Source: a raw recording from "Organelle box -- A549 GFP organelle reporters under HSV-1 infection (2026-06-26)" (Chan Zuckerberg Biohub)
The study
Live A549 human lung adenocarcinoma cells, each well carrying one GFP-tagged organelle marker, are left uninfected or infected with mCherry-tagged herpes simplex virus 1 (HSV-1) at MOI 3 and imaged on a spinning-disk confocal.

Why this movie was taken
It is one of 32 infected fields (wells B4, C4) with this marker, alongside 9 uninfected fields (well A4); nobody chose it for what it shows. Well B4, infected. Top left: GFP-tagged ACTB (actin cytoskeleton marker), a maximum projection that may not span the cells' whole depth. Top right: label-free phase reconstructed from brightfield, one plane. Bottom left: the virus's mCherry, which fills infected cells, one plane. Bottom right: Hoechst (DNA), one plane. Seven frames, at 0, 3, 6, 9, 12, 15 and 18 h after virus was added; 0.352 µm per pixel. Cells can move, divide or detach unseen between frames. Fluorescence is shown at gamma 0.7 with fixed contrast, and the brightest parts can saturate. Bleaching, drift and focus are not corrected. Fields of one well may overlap and are not independent replicates.

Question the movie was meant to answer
None is stated; it can be used to ask whether, and when, viral mCherry, GFP-ACTB, cell shape and nuclear DNA staining change after virus is added.

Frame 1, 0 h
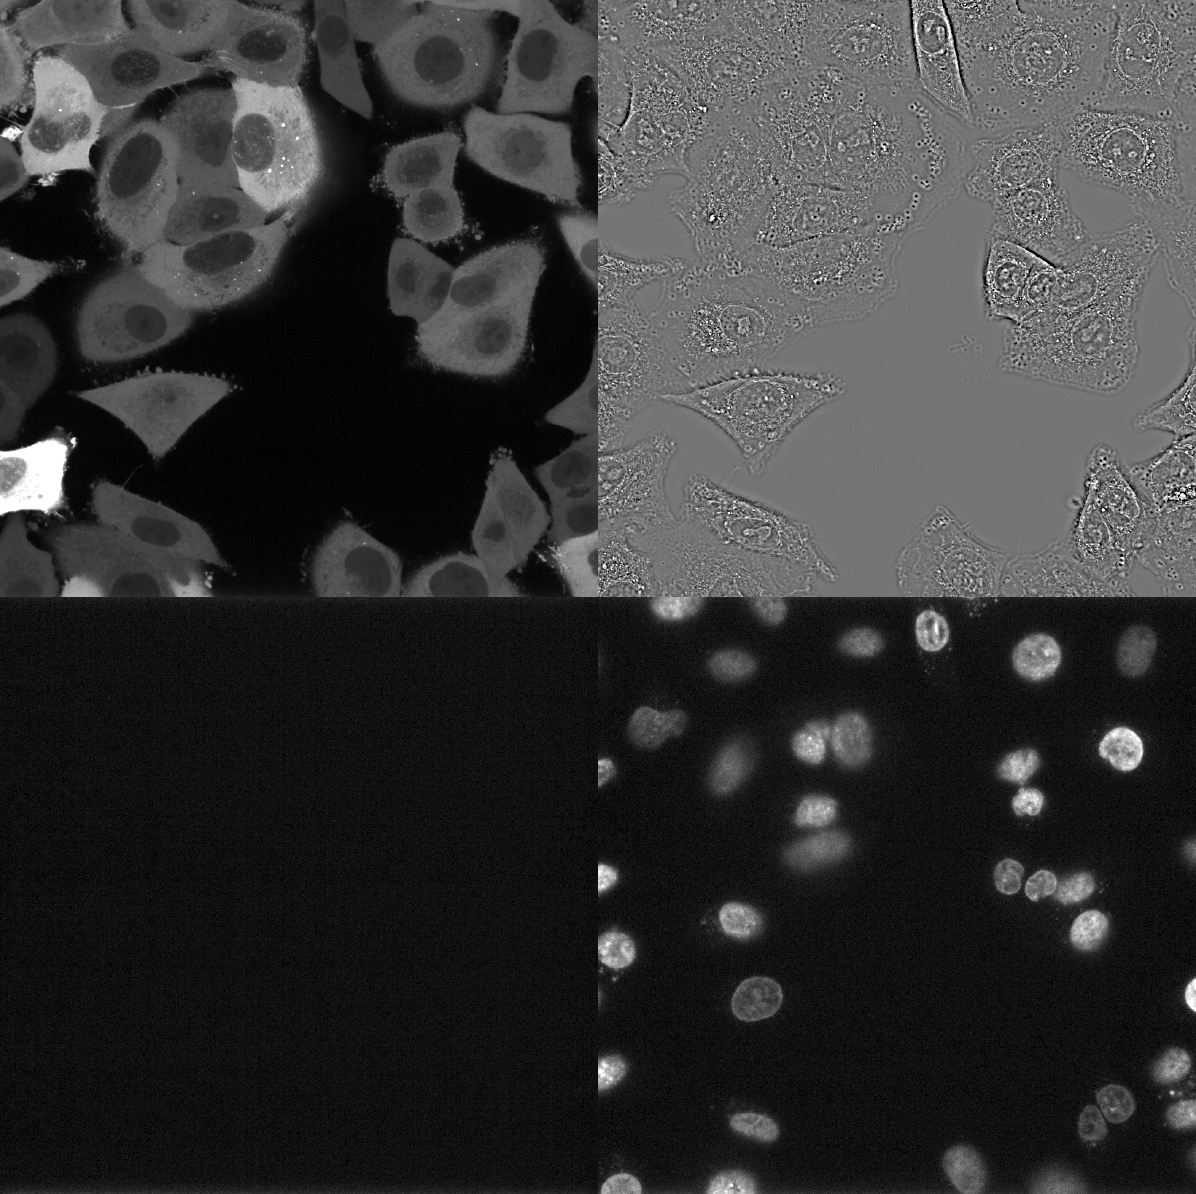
These A549 lung epithelial cells are at the very start of infection, with their normal architecture intact and no viral gene expression detectable. They lie flat in islands around bare substrate, held in shape by an actin cytoskeleton that cycles between monomer and filament to drive lamellae, adhesion and cell-cell contact. GFP-ACTB is mostly diffuse in the cytoplasm and lower in the nuclei, with few distinct stress fibres, so much of the tagged actin is probably unpolymerised or in mesh too fine to resolve. Small protrusions and beads stud many free edges, while thin lamellae show in phase. Reporter level differs greatly between cells, so each is best compared with itself later.

Hoechst shows rounded or oval nuclei with textured chromatin, and phase shows prominent nucleoli. Close pairs of small nuclei may be recent daughter cells.

HSV-1 is known to fuse with the cell, send its capsid along microtubules to a nuclear pore, and express genes and replicate DNA in the nucleus, displacing host chromatin. Viral mCherry is at background everywhere, as expected before the reporter is made, and does not rule out bound or entering virions. The movie can test when mCherry appears and whether actin, shape and chromatin change with it.

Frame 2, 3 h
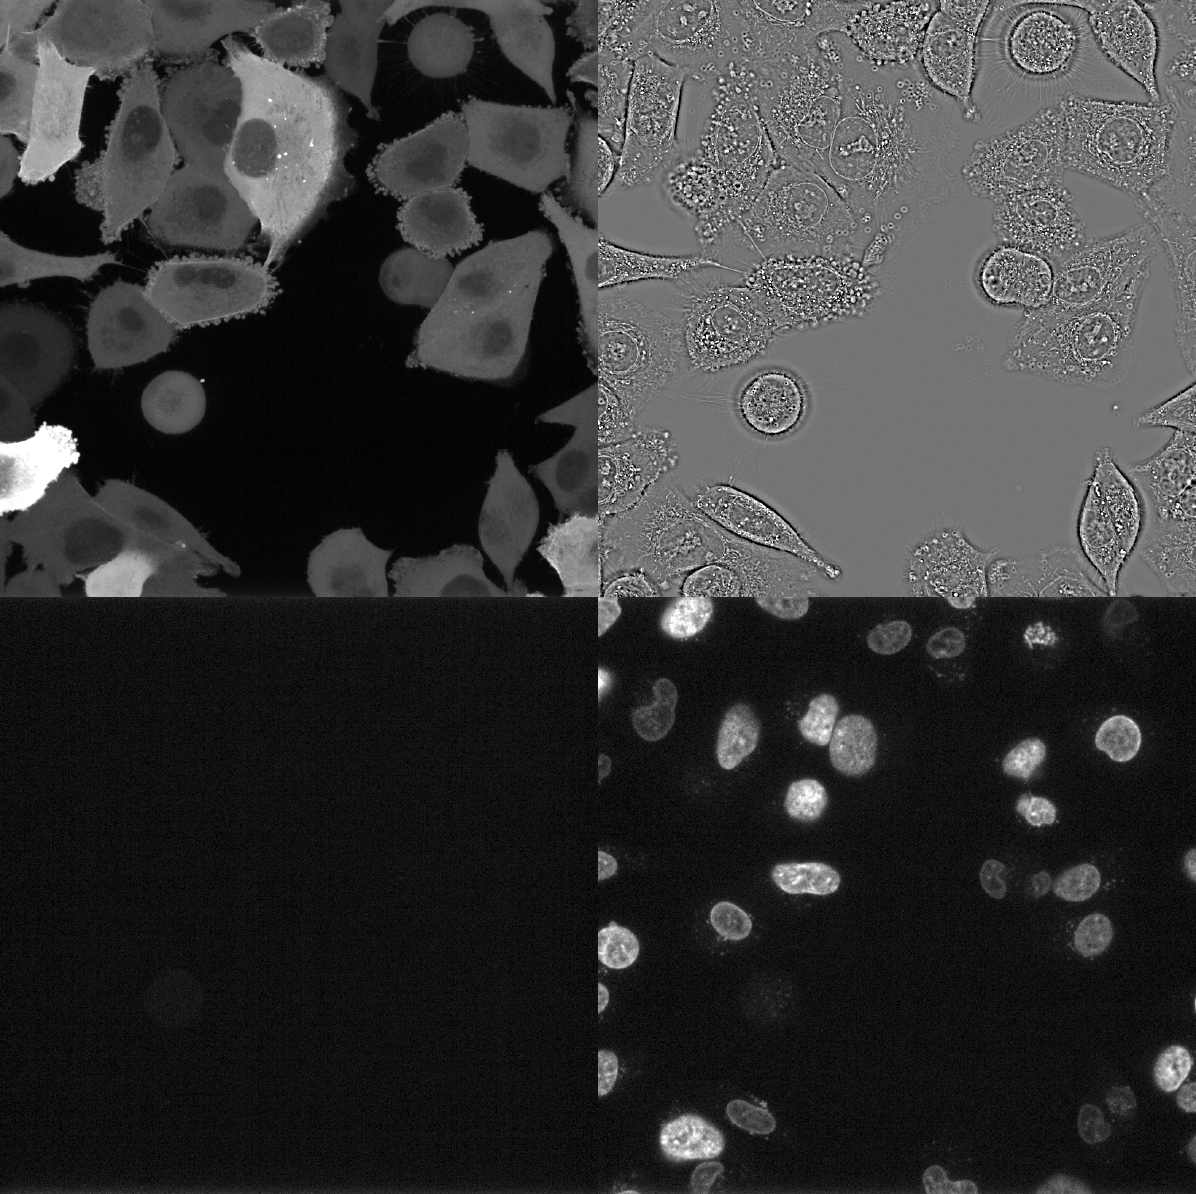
Over the first 3 h the cells begin to round and detach from one another, while viral expression is just starting in one cell at most. Several lamellae have shrunk, phase edges have thickened, gaps have opened within the left-hand island, and GFP-ACTB-labelled knobs crowd many margins. The cells still cover about the same share of the field (62% to 61%), so most remain spread. This suggests rising cortical contraction or weaker adhesion. Two uninfected fields imaged the same way instead spread from 42% to 52–54% with almost no rounding except mitosis, so routine imaging alone is an unlikely cause; something in the infected wells, virus or inoculum, probably is.

Two cells have become spheres. The one at the top, flat with an interphase nucleus at 0 h, is held by thin retraction fibres and now has clumped, condensed chromosomes, so it was not blocked from entering mitosis. The other, formerly the isolated triangular cell, carries a faint mCherry haze. The equally round mitotic cell and mitotic spheres in uninfected wells have less or none, so cell thickness does not explain it and this is probably the first viral reporter. Its DNA is out of the focal plane, leaving mitosis or virus-driven rounding unresolved.

Elsewhere, nuclei look sharper or dimmer partly through focus, so they give no clear sign of viral chromatin remodelling.

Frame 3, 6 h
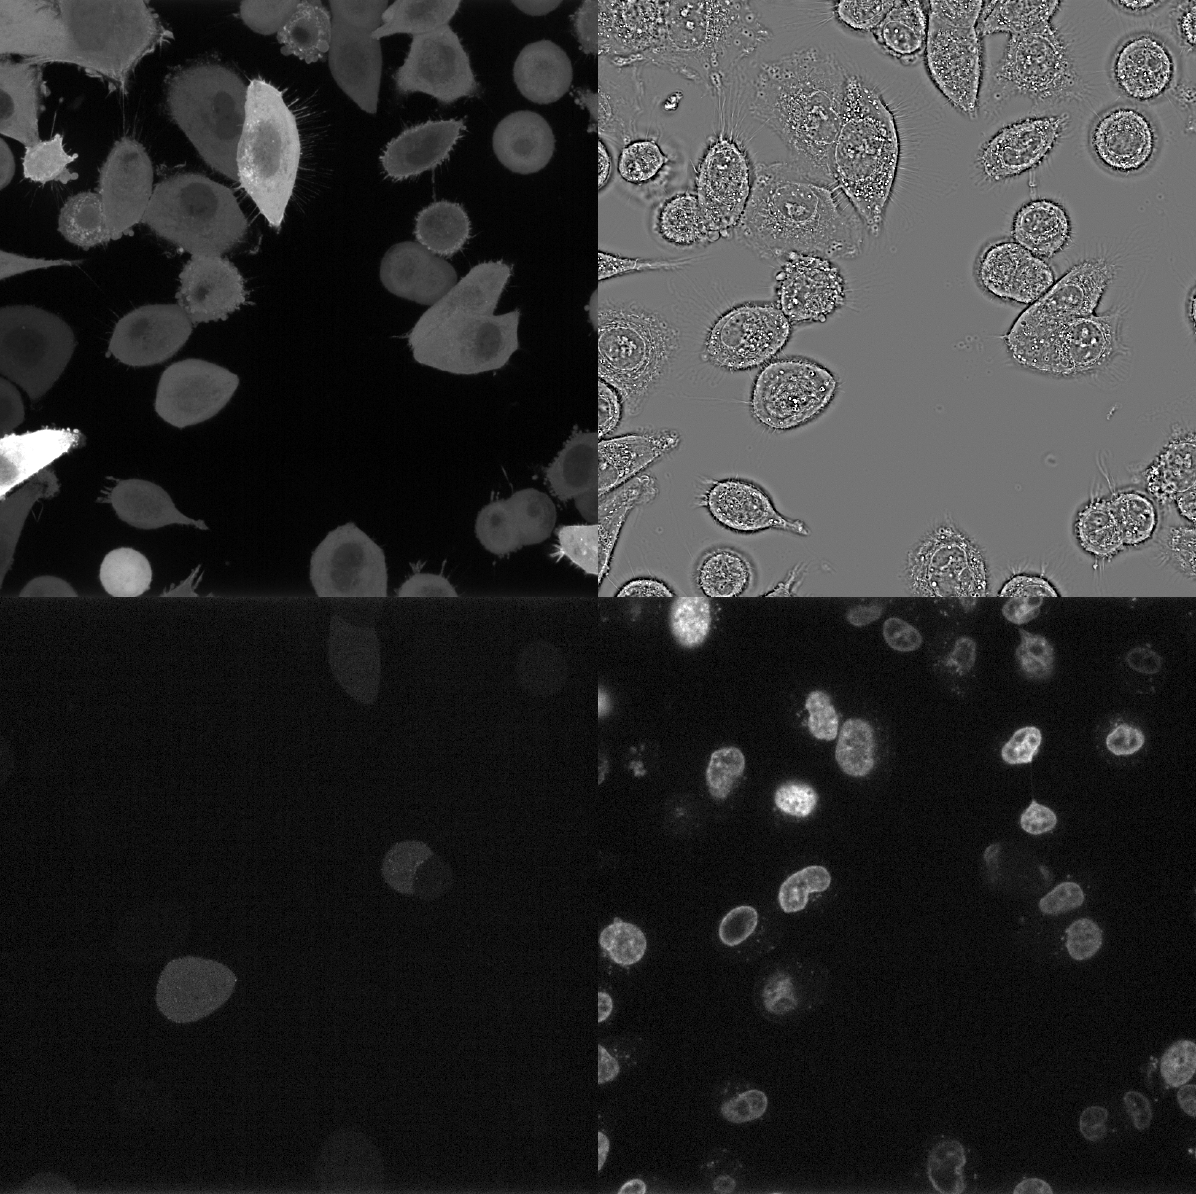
Most cells now contract strongly, while viral gene expression is clearly under way in only a minority. mCherry is strongest in the cell that was an isolated sphere at 3 h, so its earlier haze was genuine early reporter. That cell has partly respread as one cell with one irregular nucleus, which argues against a completed division. Weaker mCherry marks one of a rounded pair and an elongated cell at the top, and fainter haze marks a few others.

The area covered by cells falls from 61% to 41% as the islands break up, leaving retraction fibres where adhesions held. The large GFP-ACTB-rich cell has narrowed to a spindle, and several neighbours are spheres with interphase nuclei, so this is not mitotic rounding. Many lack visible mCherry; contraction therefore does not track reporter level. Uninfected fields keep spreading over the same hours, which favours a virus- or inoculum-linked response that starts before detectable reporter.

The cell in mitosis at 3 h has respread; its nucleus and one beside it taper toward each other along a faint Hoechst strand, so it probably completed division. A second, already separate pair of cells also stays joined by a thin Hoechst-positive strand, probably a chromatin bridge from an earlier division. Some nuclei look smaller and rim-bright, perhaps through rounding, focus or early chromatin displacement.

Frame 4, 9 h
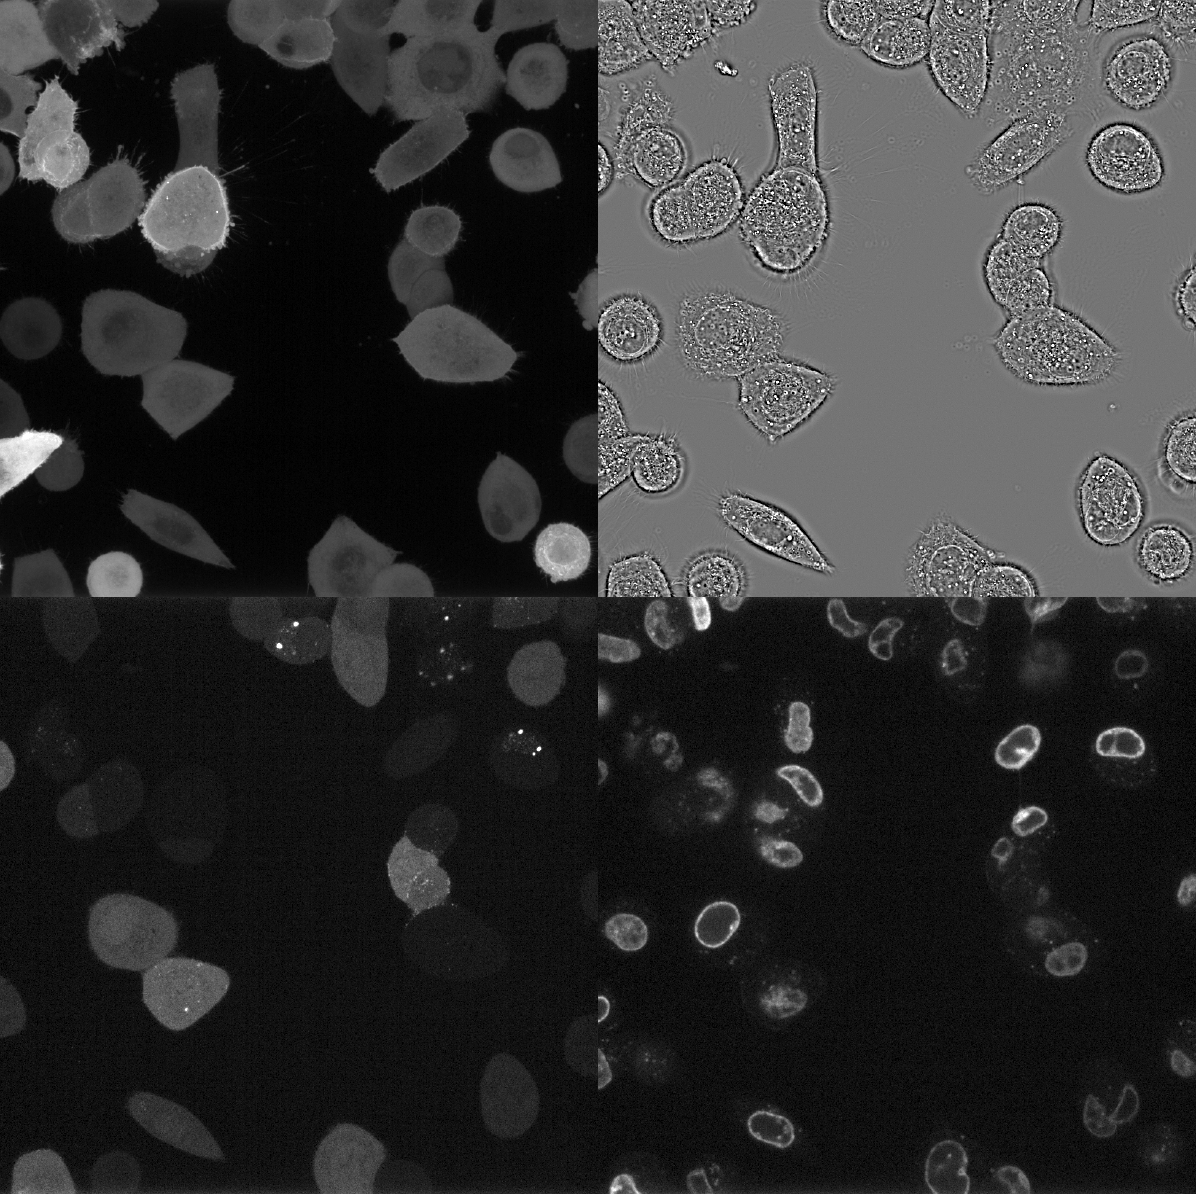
Viral gene expression is now detectable in most cells, and many nuclei look remodelled by virus. mCherry has brightened in earlier positives and appeared in many cells that looked negative at 6 h, at uneven levels that may reflect different start times or genome doses; in other HSV-1 work, onset between cells in one dish varies by more than 3 h (PMC5671993), so this need not be spread from cell to cell. Hoechst now marks thin rims around dark interiors in roughly a quarter of nuclei, sometimes split by a DNA septum. No nucleus in two uninfected fields does this. It fits viral replication compartments pushing host chromatin outward, so the rim-bright nuclei at 6 h were probably early cases. Even a rounded cell with weak diffuse mCherry shows it, so the reporter is an insensitive clock.

Contraction is not one-way. The neighbour of the first strong positive has respread as its mCherry rose and its nucleus became a clear ring, while the GFP-ACTB-rich spindle has rounded up, with a bright actin cortex and retraction fibres left behind. A few cells hold bright mCherry puncta. In the rounded right-hand cell these sit within the nucleus against its chromatin rim, so they may be reporter gathered at nuclear viral sites, or aggregate; they cannot be called virions.

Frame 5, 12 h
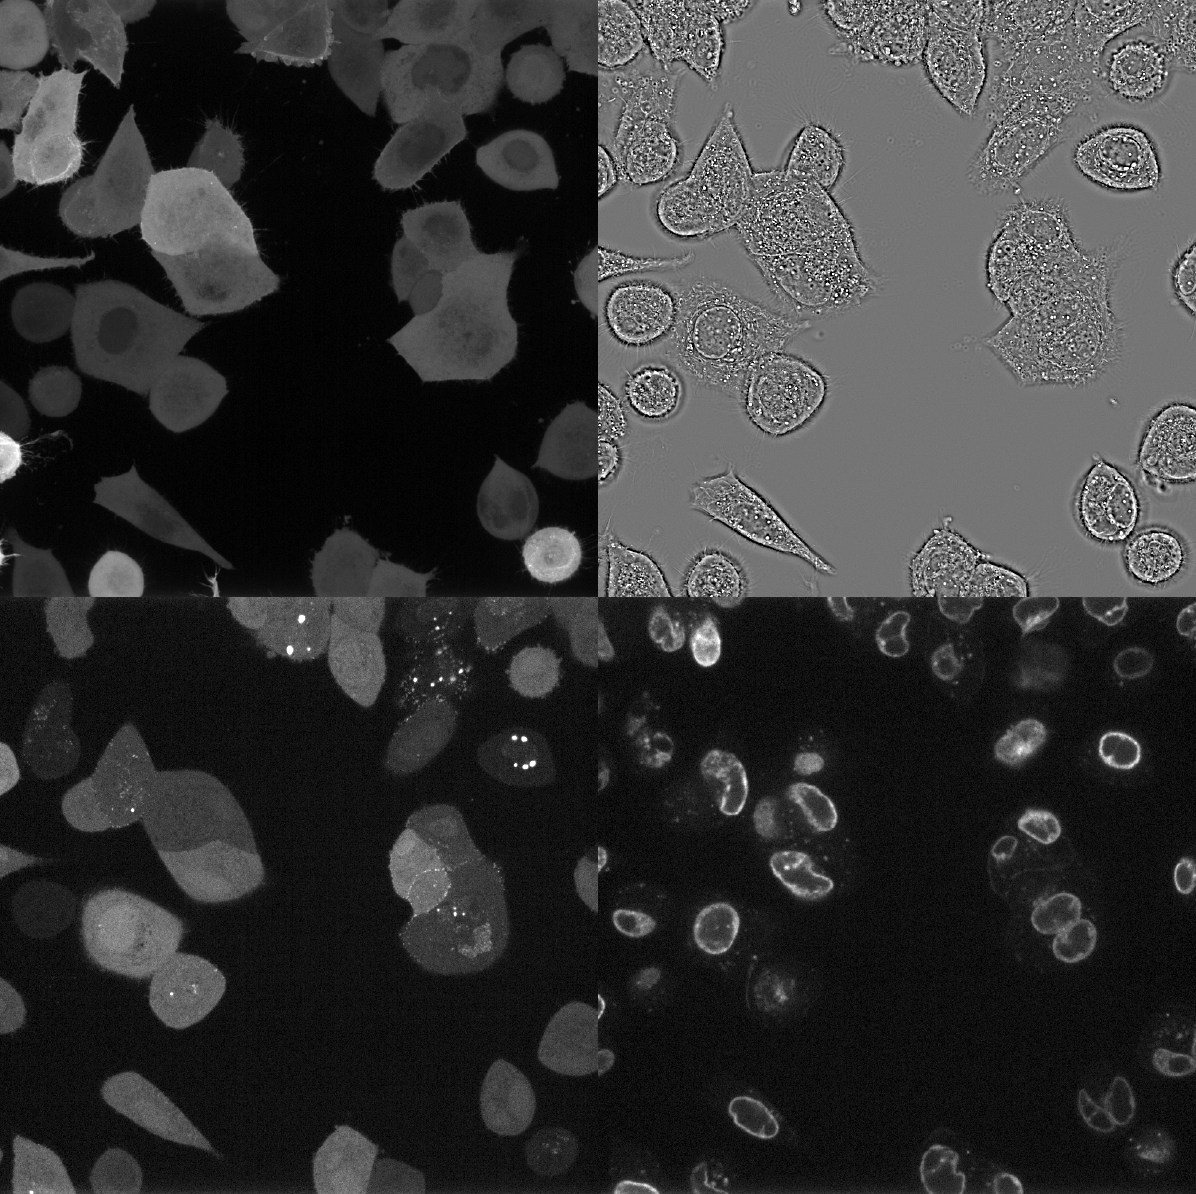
Infection has matured in nearly all cells, and many are respreading as viral expression climbs and their nuclei swell. Diffuse mCherry rises broadly, including in the GFP-ACTB-rich sphere and its lower neighbour, both almost negative at 9 h. These two have flattened into broad angular cells, and the right-hand cluster has also spread; cell cover rises from 39% to 44%. Infected cells can therefore still assemble actin and remake adhesions, so the earlier contraction was at least partly reversible. Others went the opposite way: a tapered GFP-rich cell at the left edge rounded up, trailing retraction fibres, and a spiky cell without visible mCherry shrank around a small, compact nucleus, perhaps through stress or death.

Several nuclei keep hollow, rim-bright DNA and occupy more area, for example about 190 to 255 µm² in the respread left-hand cell. In Vero cells nuclear volume also grows by 12 h as replication compartments expand (PMC6832731), though flattening would add to it here. The septum in the rounded right-hand cell's nucleus has shrunk to a stub, perhaps because compartments merged, though another plane could look similar; its mCherry puncta still lie along the chromatin rim. In the right-hand cluster, puncta line cell borders, a granular mCherry patch fills part of one nucleus in the large cell, and bright dots lie in its second nucleus. These are possibly viral assemblies, though unproven.

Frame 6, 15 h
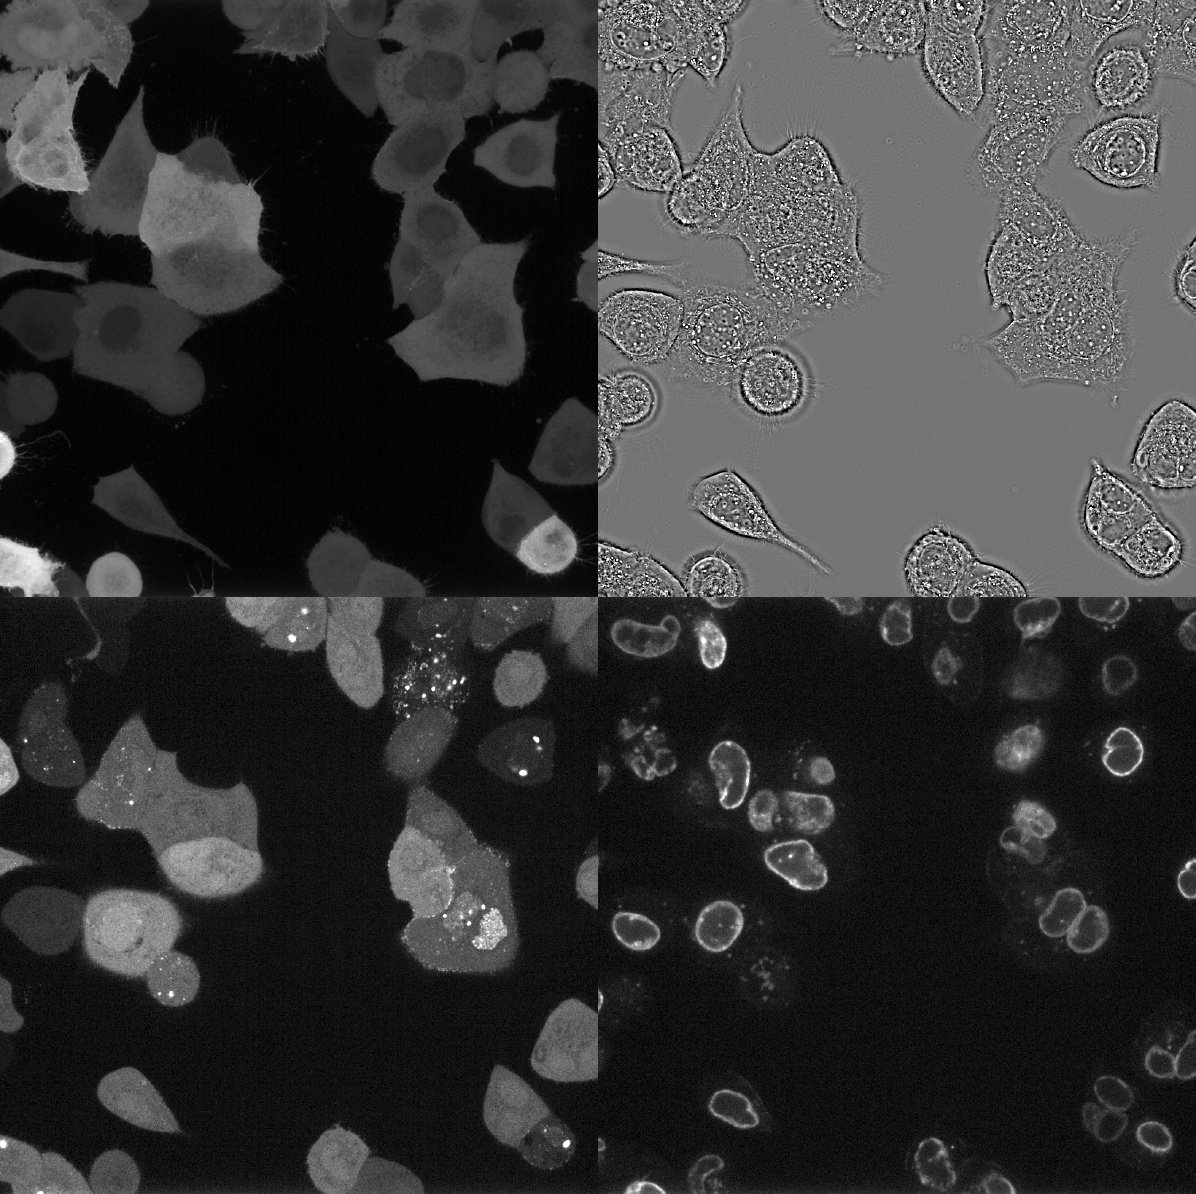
Infection moves further into a phase in which mCherry concentrates in specific structures as well as spreading through cells. In the large right-hand cell, the granular patch has brightened strongly inside one nucleus, and the adjacent nucleus, which held only a few dots, now has a fainter granular patch. Both fill the DNA-poor interior within the Hoechst rim. That repeat strengthens a nuclear explanation, perhaps reporter recruited to viral replication or assembly sites. Puncta also multiply in the upper cluster and persist along cell borders; HSV-1 is known to deliver virions to cell junctions (PMC8704881), but these spots remain unidentified.

Several nuclei have become rounder, hollower rings as chromatin stays at the rim. In the GFP-ACTB-bright pair at upper left, DNA that was already in separate bodies at 12 h is resolved into several bright-edged lobes around dark interiors, more like chromatin displaced in a multilobed nucleus than fresh fragmentation. The nucleus whose septum had shrunk is partly divided again, so a focal-plane change is likelier than compartment merging.

Respreading continues: a left-hand sphere now flattens against its neighbour, and the lower-right GFP-ACTB-rich sphere has joined the cell beside it. The first cell to show reporter, below that left-hand neighbour, instead rounds up although its mCherry stays high, so fates still diverge and reporter level does not predict them.

